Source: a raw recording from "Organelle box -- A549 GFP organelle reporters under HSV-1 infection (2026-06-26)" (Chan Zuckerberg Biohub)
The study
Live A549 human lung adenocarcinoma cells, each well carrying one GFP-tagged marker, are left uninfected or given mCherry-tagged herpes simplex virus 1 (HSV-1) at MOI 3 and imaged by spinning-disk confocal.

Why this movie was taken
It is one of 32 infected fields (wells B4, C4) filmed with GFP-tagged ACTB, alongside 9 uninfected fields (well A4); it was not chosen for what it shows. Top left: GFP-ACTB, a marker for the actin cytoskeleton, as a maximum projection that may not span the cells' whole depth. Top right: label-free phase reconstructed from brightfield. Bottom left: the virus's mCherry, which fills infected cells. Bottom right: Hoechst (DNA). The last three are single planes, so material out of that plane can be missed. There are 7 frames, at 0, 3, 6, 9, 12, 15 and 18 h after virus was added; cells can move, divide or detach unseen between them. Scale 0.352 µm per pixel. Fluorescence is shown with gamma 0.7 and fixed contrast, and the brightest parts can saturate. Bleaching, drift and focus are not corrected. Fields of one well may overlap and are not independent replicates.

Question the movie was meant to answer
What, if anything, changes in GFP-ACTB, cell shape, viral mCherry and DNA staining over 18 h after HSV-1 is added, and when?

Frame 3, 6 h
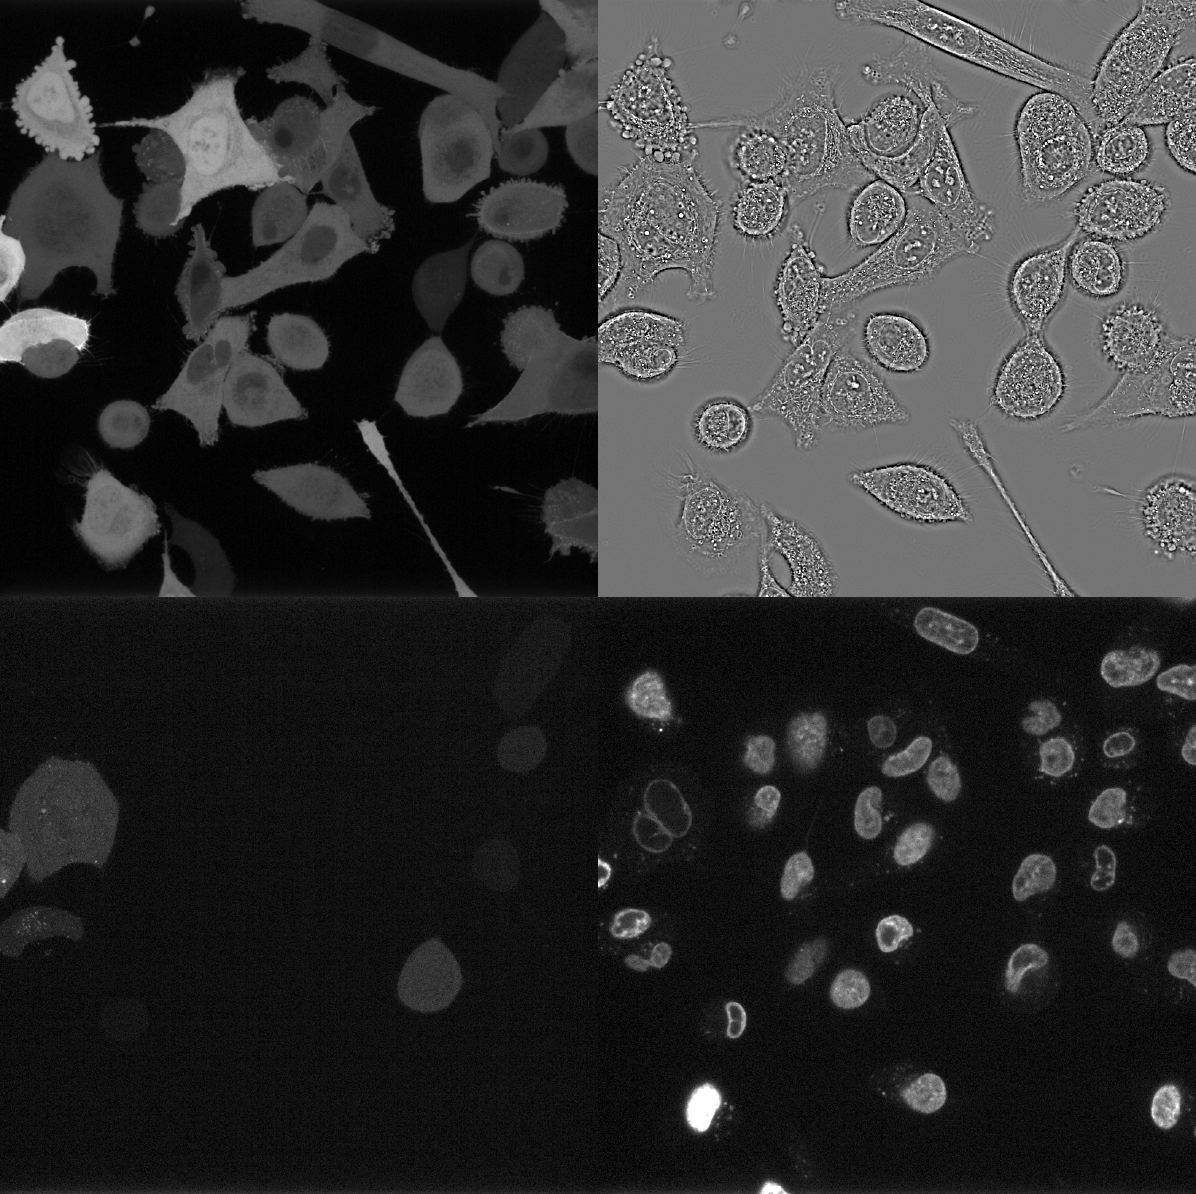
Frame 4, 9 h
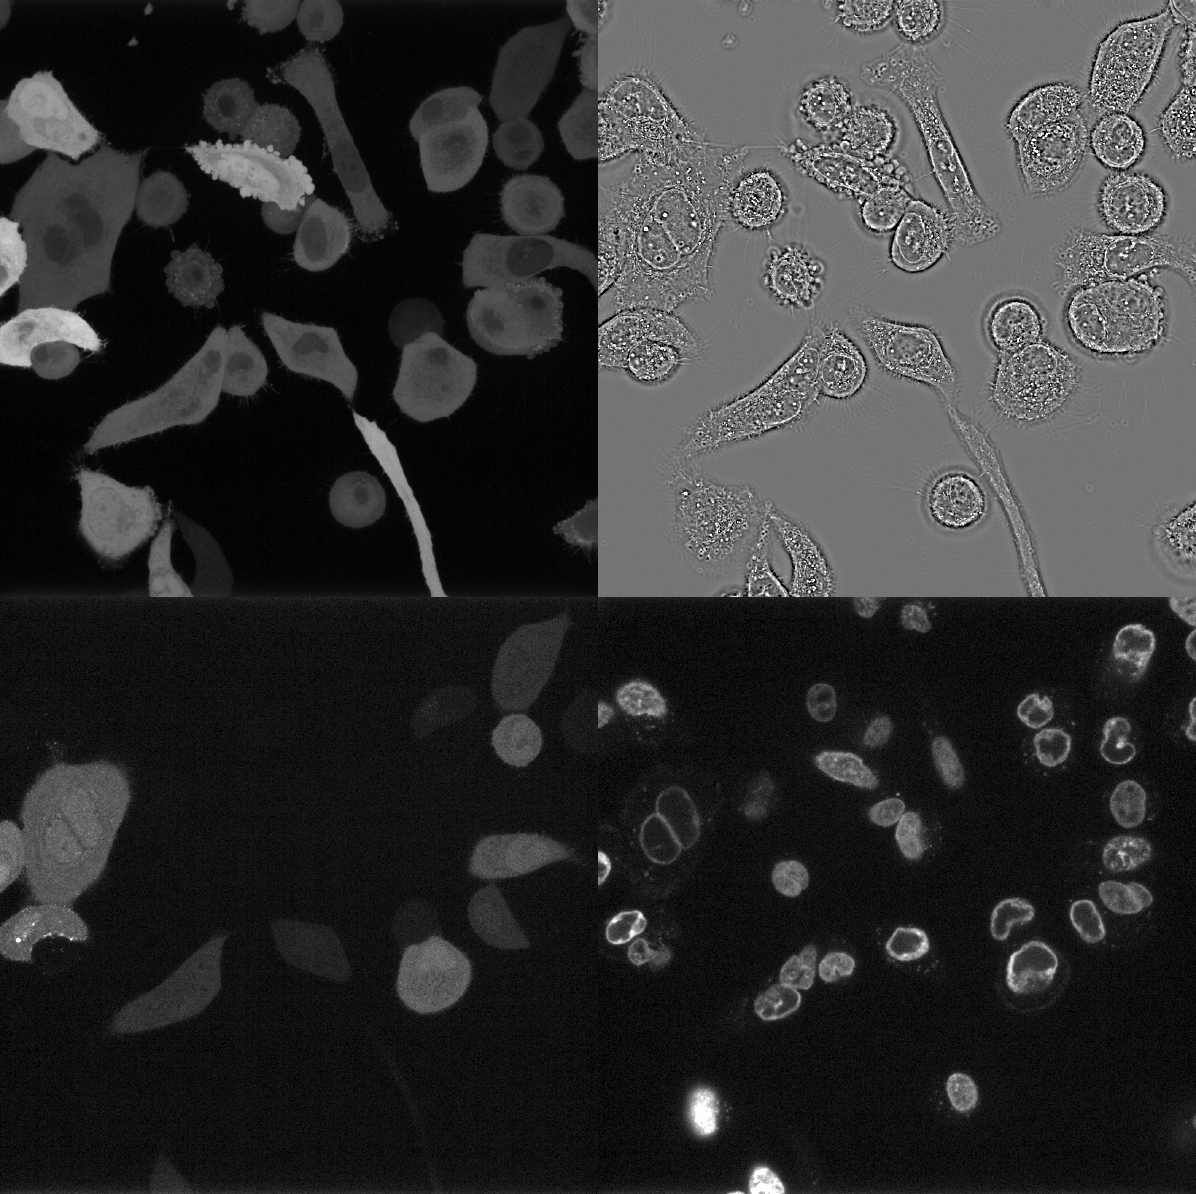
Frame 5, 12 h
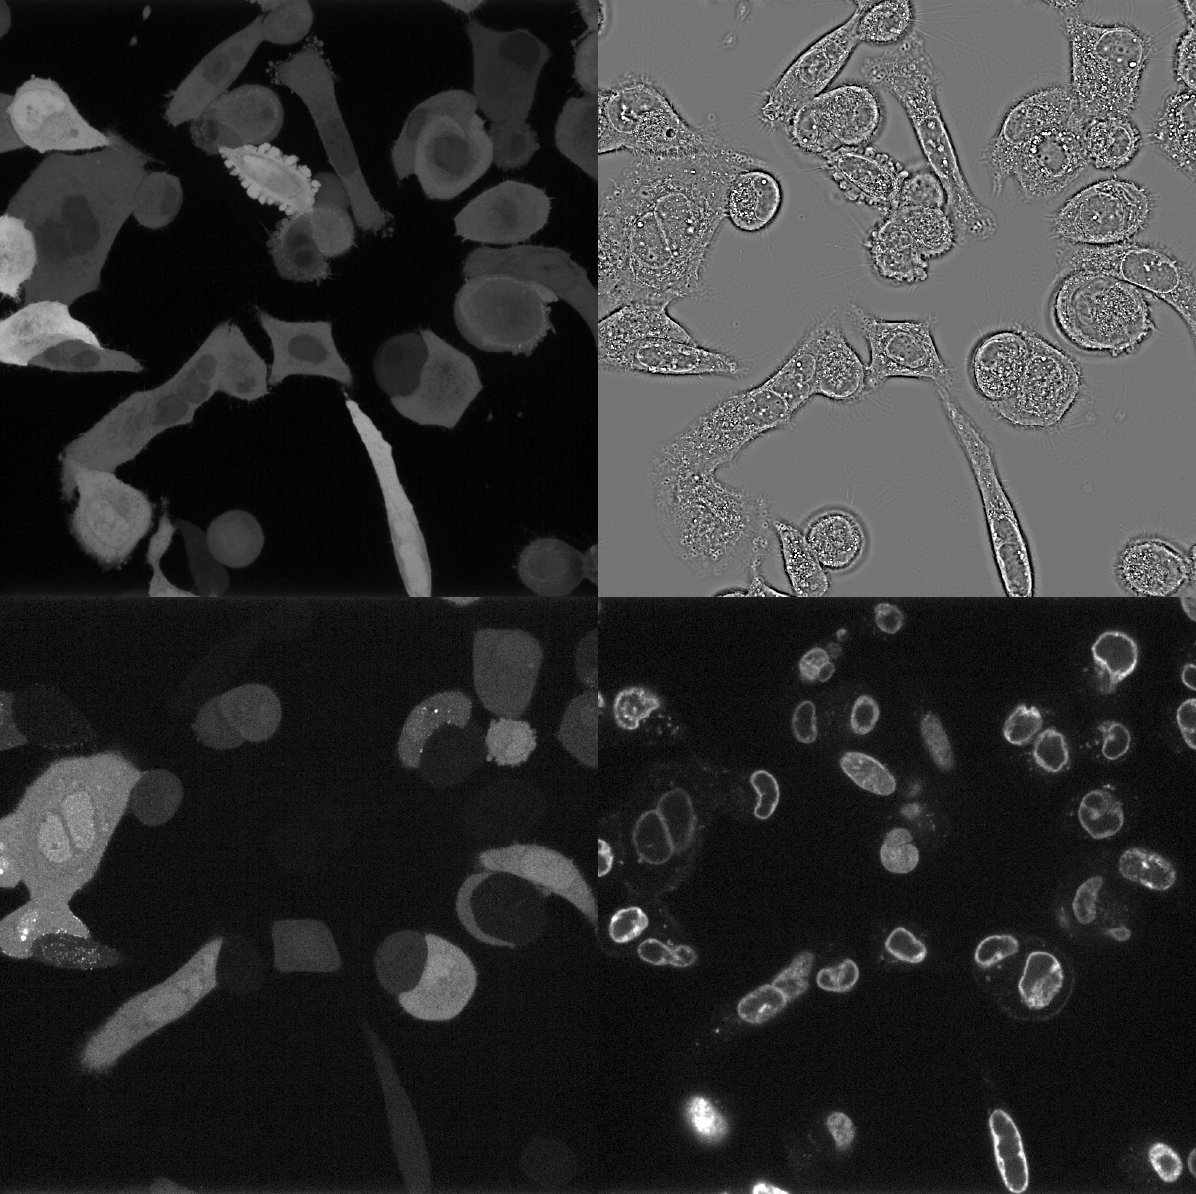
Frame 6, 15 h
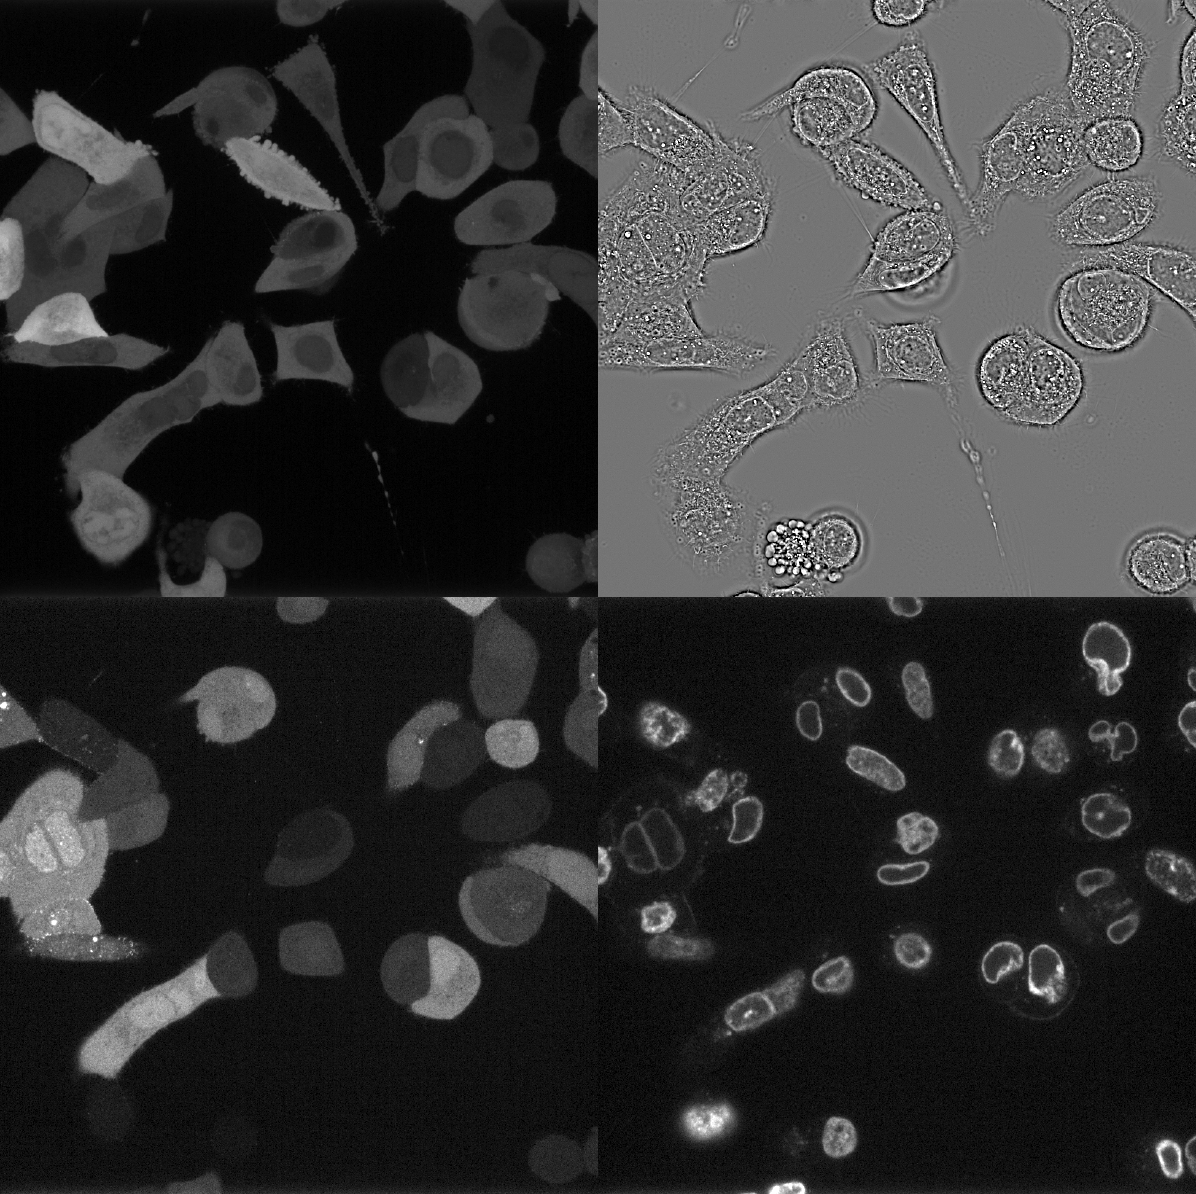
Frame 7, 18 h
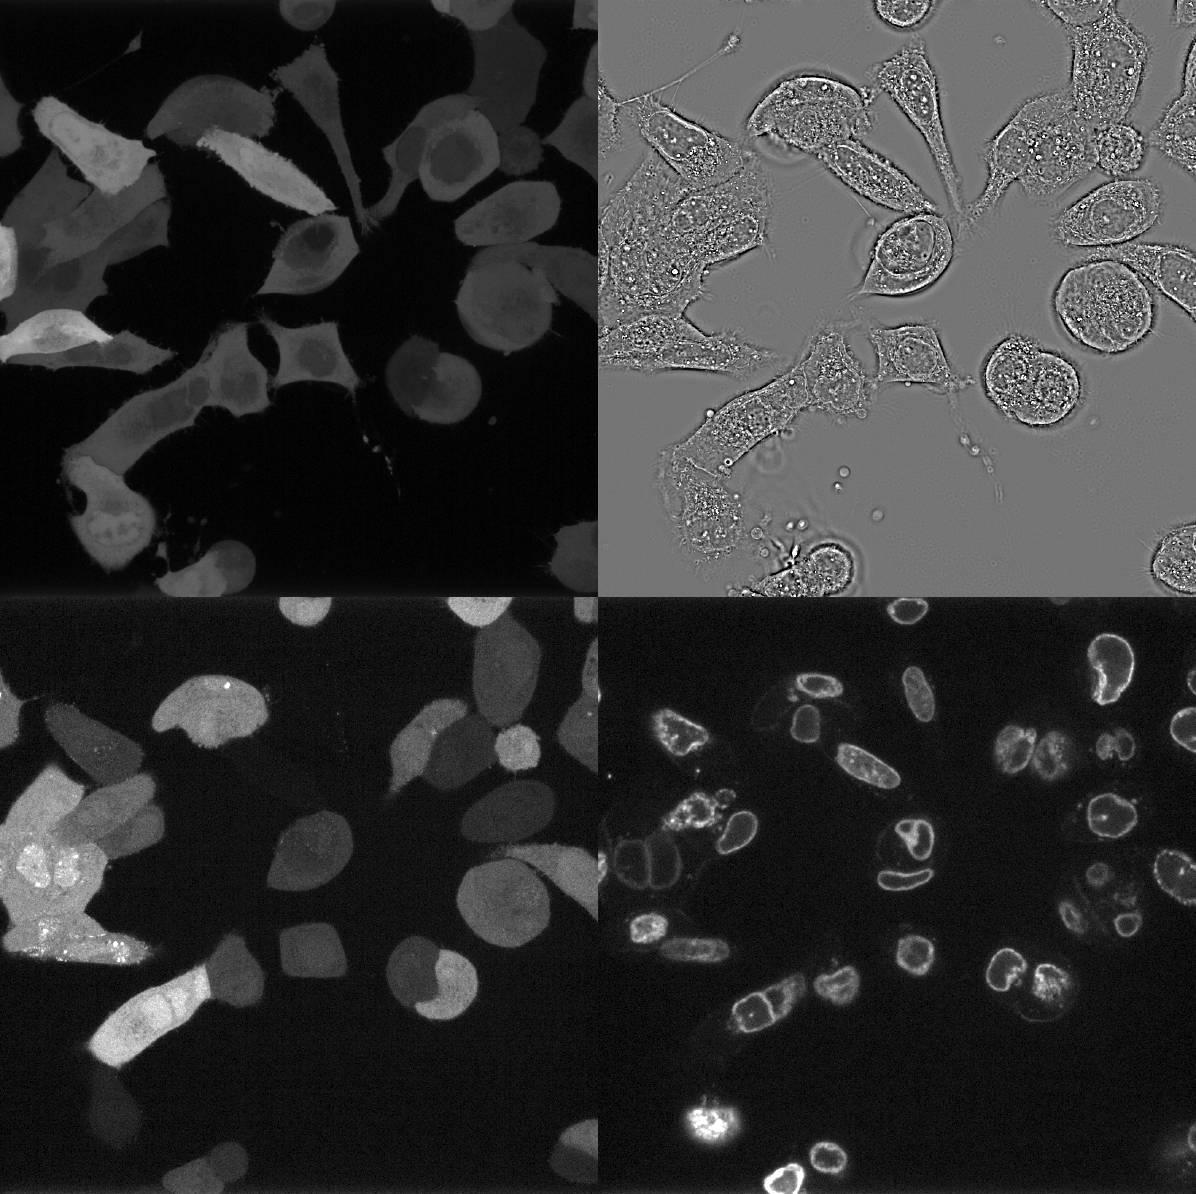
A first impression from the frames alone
Cell-in-cell-like pairs in which the curved outer cell has the brighter mCherry. Seen: from 12 h several mCherry-positive cells curve as crescents around a rounder, dimmer partner. The rounded pair is already touching at 9 h. The brighter cell is the crescent in the clear pairs, and the sharp mCherry step lasts for hours in some of them. Known: entosis and other cell-in-cell invasion need actin and favour loosely attached epithelial cells, which describes this field after retraction. Inference: infected cells may soften or lose cortical tension and so get indented by, or wrap around, stiffer and less infected neighbours. The repeated bright-outside, dim-inside order is not explained by the background. Simple crowding of rounded cells, or one cell lying on another, could look the same in one plane.

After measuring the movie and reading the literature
Some herpes-infected cells wrap around neighbours
In herpes-infected lung cancer cells that have rounded up and pulled back, a few cells curl around a rounder neighbour, but the cell with more viral fluorescence was on the outside in only 25 of 53 measured contacts, against 19 the other way, so no general rule is shown.

What came out against the finding comes first. The first reader saw a repeated order: bright cell outside, dim cell inside. I traced 53 contacts with a clear mCherry difference at 12 h in four infected fields. The bright side was concave in 25, convex in 19 and flat in 9 (p=0.45). Counting each bright cell once gives 19 against 13 of 42. Where GFP-ACTB also differs, mCherry is 8 against 8, while GFP gives 12 against 4. Strong bends lean towards bright-outside (9 against 3), but shifting the clicked endpoints weakens this to 8 against 6. The deepest wraps are 3 of 3, from only two host cells. The order is not a general rule.

The shapes are real. After HSV-1 is added the cells retract strongly by 9 h, while cells in two uninfected fields spread. Among the four named pairs, the lower-right and upper-right are curved side-by-side contacts covering about a third and a half of the dim cell, unchanged for 6 h. The right-edge pair goes from a straight contact at 9 h to a thin bright crescent at 12 h, then becomes nearly uniform by 18 h. Only the central teardrop is convincing as cell-in-cell-like: two adjacent cells with equal trace mCherry at 12 h become, at 15 h, an oval cell with its own nucleus inside a cell with a flattened nucleus. Its mCherry contrast is small, 50/73 then 101/113.

The mechanism is untested. No stiffness, membrane-dye, z-stack, blocking or blinded test was possible. Timing is mixed: in two pairs the outer cell was brighter before wrapping, but the teardrop cells were equal. In a C_4_1 pair the round cell stays near background while its host brightens, which fits delayed infection of the inner cell. Uneven rounding and adhesion, with occasional partial entosis, is my preferred reading.

Could the imaging produce it? mCherry, phase and Hoechst are single planes and GFP is a projection, so overlap of two cells can mimic nesting. In the two pairs with enough GFP contrast, the dim area keeps its own level, which argues against a thick overlying layer, not a thin one. Side-by-side stacking remains possible for any pair. Display scaling does not create the outlines, which agree across channels.

Nearest known is entosis in adherent tumour cells (PMC5624876), with rounding-driven entosis (PMC5505699). Only the HSV-1-infected A549 setting is left as new. Two uninfected fields showed no nested pairs by eye but are not matched for rounding, so infection-specificity is not shown. The archive's 3D stacks could test enclosure.

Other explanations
(1) Infection softens cells, so more infected cells wrap less infected ones (first reader): about 12%. For: 3 of 3 deepest wraps, though only 2 hosts; 9 v 3 at >0.2; in the lower-right and right-edge pairs the outer cell was brighter before wrapping. Against: 25 v 19 overall, 19 v 13 per bright cell, 8 v 8 where both labels differ; the teardrop cells were equal (25/25) one frame before wrapping. Stiffness untested.
(2) Outer or spread cells express more virus, or the inner cell is delayed: about 15%. For: the C_4_1 round cell stays near background (21, 22, 26) while its host rises 26, 61, 97; the B_4_12 late pair becomes nested with the inner dimmer, 106/160. Against: inner cells of the right edge and teardrop catch up; cell size and virus dose per cell not measured.
(3) Crowding, or one cell lying on another, as the whole explanation: about 13%. Fits the lower-right and upper-right contacts, whose wrap is static. Fits poorly with the teardrop. Cannot be excluded in any pair without z-stacks.
(4) Fusion of the right-edge pair only. For: mCherry nearly uniform at 18 h. Against: GFP stays unequal (114/151) and outer mCherry rises rather than falls; later infection of the inner cell does as well.
(5) Camera, display or tracing artefact: does not explain the outlines, which agree across channels.

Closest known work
Nearest: PMC5624876 (opened, excerpts): entosis in adherent A431 and MCF7 cultures at 1.5-2%, rounded inner cell, crescent outer nucleus, actin required. Same: the teardrop's geometry, adherent culture. Differs: no virus; enclosure shown by electron microscopy, which is lacking here.
PMC5505699 (opened, excerpts): rounding and loss of adhesion drive entosis in adherent epithelium. Differs: mitosis or Cdc42 loss, not infection.
PMC12524069 (opened, excerpts): stiffer inner cell drawn into softer outer cell. Differs: no infection.
PMC12818678 (opened, excerpts): nuclei soften during HSV-1 infection, by AFM in Vero cells. Differs: nucleus, no cell pairs.
PMC7563411 (opened, word search only): entosis review, no match for virus, infection or herpes.
PMC9257086 (abstract only): mechanical extrusion of bacterially infected cells. Differs: infected cells are squeezed out.
Checks returned no paper on cell-in-cell structures in HSV-infected epithelium. What is left as new is only the setting: HSV-1-infected A549 cells.

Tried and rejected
Automatic watershed interfaces mostly traced cell-background and nuclear edges, so their 87 v 10 convex count was discarded. The replacement list was made by one unblinded observer; dropping four poor traces and jittering endpoints did not produce a significant order, and jitter weakened the >0.2 lean to 8 v 6. Contacts are not independent: several share a cell, and fields of a well may overlap. Wrap fractions depend on threshold; the 1.00 for the late B_4_12 pair and the right-edge values are unreliable. Some a check discs fell on nuclei and were replaced in a check. Full fusion of the right-edge pair was not accepted. Frames are 3 h apart; teardrop identity from 12 to 15 h rests on GFP levels (88/178, then 90/172).

